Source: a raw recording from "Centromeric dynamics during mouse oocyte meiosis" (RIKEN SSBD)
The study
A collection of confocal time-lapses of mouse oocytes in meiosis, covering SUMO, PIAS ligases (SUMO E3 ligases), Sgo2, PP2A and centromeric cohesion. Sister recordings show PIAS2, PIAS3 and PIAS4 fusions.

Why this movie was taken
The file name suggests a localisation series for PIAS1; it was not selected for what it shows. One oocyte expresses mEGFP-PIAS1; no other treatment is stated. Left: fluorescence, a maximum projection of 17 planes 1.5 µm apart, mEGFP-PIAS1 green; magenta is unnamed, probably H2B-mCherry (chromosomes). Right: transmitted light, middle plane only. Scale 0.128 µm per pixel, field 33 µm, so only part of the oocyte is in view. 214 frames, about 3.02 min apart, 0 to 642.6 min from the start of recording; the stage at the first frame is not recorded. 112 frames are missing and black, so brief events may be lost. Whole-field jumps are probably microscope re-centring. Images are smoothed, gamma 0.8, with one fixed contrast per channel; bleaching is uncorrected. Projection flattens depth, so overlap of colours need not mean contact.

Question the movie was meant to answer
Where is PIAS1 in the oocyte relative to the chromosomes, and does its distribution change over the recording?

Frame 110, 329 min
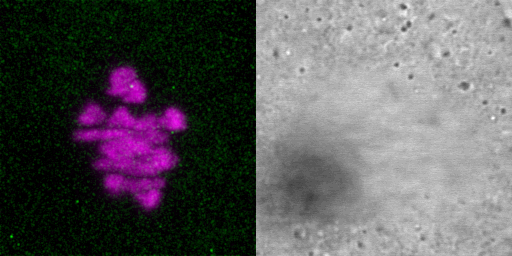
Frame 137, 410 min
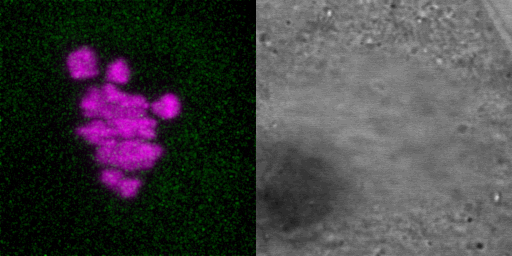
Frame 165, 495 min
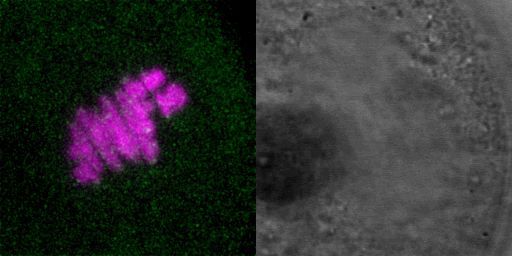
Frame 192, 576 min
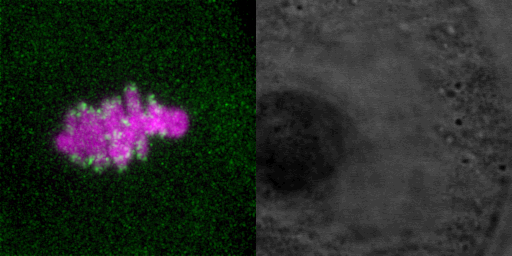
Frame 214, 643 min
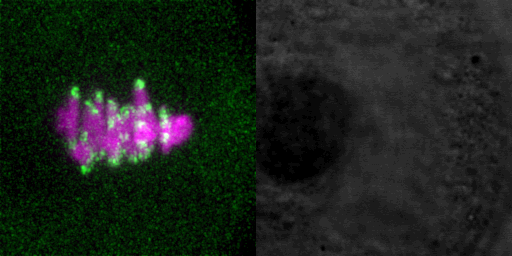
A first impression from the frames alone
PIAS1 accumulates at bivalent ends hours after the chromosomes have aligned. Seen: no chromosomal excess up to about 434 min, faint haze at about 440-460 min, end foci by 531-537 min, bright foci through 643 min, while cytoplasmic signal rises only modestly. Known: mouse chromosomes are telocentric, so outer bivalent ends under tension should carry centromeres. Inference: PIAS1 or its binding site changes during late metaphase I, through altered phosphorylation, SUMO-modified centromeric proteins or CPC/Sgo2-related binding. PIAS1 could then modify centromeric substrates near the time when pericentromeric cohesin must be protected. The notes report late chromosomal foci in sister oocytes, which argues against a peculiarity of this cell. Slow accumulation of the exogenous fusion remains the main alternative.

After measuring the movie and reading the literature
PIAS1 returns to chromosome ends late in meiosis
In maturing mouse eggs a tagged SUMO-attaching enzyme leaves the chromosomes for about five hours and then gathers in dots near their pole-facing ends, before the chromosomes separate in three of four eggs and only during separation in the fourth.

PIAS1 attaches SUMO to other proteins. Nothing in these movies marks centromeres, shows endogenous PIAS1 or perturbs it, so place is inferred and cause is untested. What is seen is when a tagged PIAS1 binds the chromosomes.

In L7 most mEGFP-PIAS1 disperses when the nucleus breaks down. Weak dots on the bivalents peak near 75 min and fade by 112 min; the first reader missed them. About five hours without clear excess follow. From 440-480 min, depending on the threshold, signal builds: excess goes from 0.7 to 41.7 while the cytoplasm rises 1.8-fold and the chromosome label stays flat. Late foci lie mostly towards the plate's outer edges, 71-86% beyond 1.5 µm from its midline against 46-56% of chromosome area, though one early frame shows no such bias. Mouse chromosomes are telocentric, which makes centromere regions likely.

All four PIAS1 oocytes gain late foci; three do so in metaphase I. L7 and L9 do not divide in the recording and may be delayed, so their signal could be exaggerated. L2 alone loads, from 437-461 min, and then divides, near 542 min. L4 divides by about 426 min without visible foci, has faint signal in anaphase and bright foci by 531 min. One PIAS2 movie lacks such foci and one PIAS4 movie has weak whole-chromosome signal.

From nuclear breakdown, onset lies between 395 and 491 min in all four over every analysis choice, whereas anaphase differs by about 200 min or more. That suggests timing by maturation, but L4's onset coincides with anaphase and L9 is later than the rest. Polar-body chromosomes of the same age are nearly empty: 10.1 against a ring of 9.4 in L4 and 7.2 against 5.2 in L2, while the oocyte sets read 52.0 and 77.8. In L2 both sets carried foci in anaphase. So the cytoplasm's state matters, not time alone.

Build-up of injected protein is the main rival. Its simple form fails in L7 and L9, which bind more at 60-95 min than at 300-420 min although their cytoplasmic signal is then about half; L4 and L2 cannot test it. Projection cannot explain a 200-min rise seen side-on and end-on.

The probable source, Ding et al. 2018, could not be opened. The nearest opened paper, PMC8094117, cites it for PIAS at oocyte centromeres; another cites a need after anaphase I. The place is known. Metaphase I arrival is the possible addition, and the source may already show it.

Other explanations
1. Build-up of the injected fusion, binding following concentration: about 20%. For: the ring rises in all four. Against, in 2 of 4: L7 excess 8.6 at ring 5.7 (60-95 min) but 0.7 at ring 10.2 (300-420); L9 11.0 at ring 4.0 but -0.3 at ring 8.8. Caveat: the early signal could be residual nuclear PIAS1 bound in another way, although it rises again after a trough in both. L4 and L2 have no early phase and cannot give this test. Co-operative binding not excluded.

2. Anaphase I as the trigger: about 3%. For: L4. Against: L7, L9, L2.

3. Abnormal load in delayed or photodamaged metaphase: about 10%. For: L7 and L9 do not divide by about 600 min after breakdown. Against: L2 divides about 80-105 min after onset.

4. Projection, focus, rotation, compaction or display artefact: about 2%. A maximum projection can move foci within the outline and inflate noise, but noise inflation would also affect the ring and the flat earlier period. L2 (end-on) and L7 (side-on) agree. L9 rotates at about 465-490 min, so its onset is uncertain. Missing frames could hide brief events, not create a 200-min rise.

5. Telomere-associated and not centromeric signal: adjacent at telocentric ends and not separable here.

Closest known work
NEAREST OPENED: PMC8094117 (passages): says, citing Ding 2018, that PIAS ligases are at centromeres in vertebrate mitosis and oocytes; same protein family and place. Its own data are yeast. Left as possibly new: the metaphase I onset (3 of 4), the silent interval, and the early phase (2 of 4).
PMC12436617 (opened, passages): cites PIAS/SUMO need after anaphase I; targets unknown.
PMC8206635 (opened, passages): review; SUMO2/3 at the centromeric region in MI and MII mouse oocytes; SUMO rather than PIAS1.
PMC11496499 (opened, passages): Aurora-B and SUMO-2/3 colocalise in pre-MI, MI and MII mouse oocytes; no PIAS1 result in passages.
PMC6679583 (opened, passages): worm PIAS orthologue follows SUMO in early anaphase; different site.
PMC8013787 (opened): no SUMO passage returned.
PMC5222697 (not opened, abstract only): worm PIAS and ring complex.
Ding et al. 2018 (no PMC id found, not opened): probable source.

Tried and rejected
Constant-affinity concentration model: fails in L7 and L9, untestable in L4 and L2. Strict anaphase trigger: fails in 3 of 4. Foci always precede anaphase: fails in L4. A general early phase: absent in L4 and L2. Pure elapsed time: weakened by empty polar-body chromosomes and L9's later onset. L4 values at 462-513 min, including its apparent rise in excess/ring to about 1.1, are from the polar body and were not used as oocyte loading. Absolute brightness across movies: not compared, contrast is set per movie. Peak counts: not used as centromere counts; frames 26-28 include noise texture.

